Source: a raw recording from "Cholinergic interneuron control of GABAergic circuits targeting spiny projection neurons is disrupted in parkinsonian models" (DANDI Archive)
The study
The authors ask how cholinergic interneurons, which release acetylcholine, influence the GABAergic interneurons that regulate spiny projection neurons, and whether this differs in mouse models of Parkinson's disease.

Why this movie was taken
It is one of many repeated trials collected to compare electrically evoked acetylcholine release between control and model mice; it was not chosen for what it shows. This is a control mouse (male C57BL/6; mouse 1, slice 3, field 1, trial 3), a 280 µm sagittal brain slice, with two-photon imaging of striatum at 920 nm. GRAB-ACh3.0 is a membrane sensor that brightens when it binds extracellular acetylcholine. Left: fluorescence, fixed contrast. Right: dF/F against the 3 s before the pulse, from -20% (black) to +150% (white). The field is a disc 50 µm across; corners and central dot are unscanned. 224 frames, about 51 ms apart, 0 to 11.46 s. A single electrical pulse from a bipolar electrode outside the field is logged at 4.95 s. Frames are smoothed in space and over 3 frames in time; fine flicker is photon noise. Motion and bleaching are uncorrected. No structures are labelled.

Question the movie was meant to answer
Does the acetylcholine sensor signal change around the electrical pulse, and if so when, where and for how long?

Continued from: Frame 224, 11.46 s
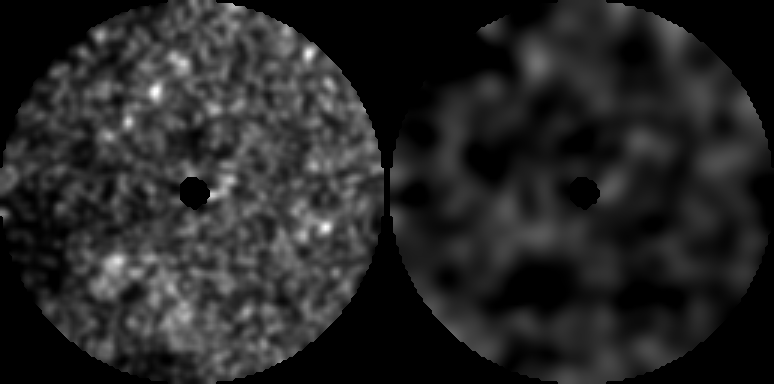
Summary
Striatal cholinergic interneurons are few, but their dense axons release acetylcholine throughout the neuropil, where acetylcholinesterase destroys it quickly. GRAB-ACh3.0 reports transmitter reaching sensor-bearing membranes, with its own slower unbinding added.

From 0 to about 4.8 s the neuropil was at rest: weak dF/F patches came and went like noise over a slow decline of several percent, probably bleaching, which leaves tonic or unsynchronised release undetected. Around the pulse logged at 4.95 s, the signal rose weakly near the centre (4.88 s), then across most of the neuropil (4.93 to 4.98 s). The field average peaked at about 55% above baseline at 5.04 s, with the strongest areas near 90 to 110%. Many varicosities probably released together. The average had halved by about 5.34 s and was about 17% at 5.50 s. A tail of about 7% was still measurable at 5.96 s, and by 6.42 s the field was close to its pre-pulse state. This fits one brief burst, rapid hydrolysis and slower sensor unbinding; in other striatal slices, inhibiting acetylcholinesterase prolonged this sensor's single-pulse signal (PMC13449880). No second shared rise or lasting undershoot followed, up to 11.46 s.

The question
Yes, the sensor signal changes around the pulse. The movie answers clearly that it rises and for how long, about 1.5 s in all, but only partly where. The frames from 4.88 to 5.04 s show the rise, 5.09 to 5.50 s most of the fall, and 5.50 to 6.42 s the tail and return to baseline. The response is broad but uneven, weakest in the dim area and adjoining large bright patch, which rise only about 20%. Three-frame smoothing explains how it can appear before the logged pulse. Scan order probably explains its central start, since a strong response in another control animal, recorded the same way, also steps up at the centre first; so neither exact latency nor spread can be read. Without a drug control or an unstimulated trial, attributing the rise to evoked acetylcholine rests on its timing, size and breadth.

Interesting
1. The large bright patch responded little (about 15 to 25% from 4.98 to 5.19 s, against about 65% at the peak in the upper and right-hand field). It may hold autofluorescent or internal, unexposed sensor, a soma, or few release sites nearby. The weak response is fairly certain in this trial; its cause is not. Saturating acetylcholine with a cholinesterase inhibitor would test sensor responsiveness, and labelling cholinergic axons would show local innervation.

2. A rim spot beside the dim area reached the top of the scale at 4.98 s and its core was still there at 5.19 s, while the surrounding neuropil was declining. It could be prolonged local release or poor clearance, but a bead brightening there late, and a slow drift of the tissue (about 0.5 µm by the end), make movement likelier. Confidence in a hotspot is low. Repeated trials with a second, inert fluorophore and motion correction would test it.

3. No visible undershoot or rebound followed the burst. Cholinergic firing may not have paused, or tone may be too low to reveal a pause. The absence of a large change is moderately certain, though the sensor's slow tail and bleaching could hide a small one. Cell-attached recordings, averaged trials and muscarinic antagonist would separate these possibilities.

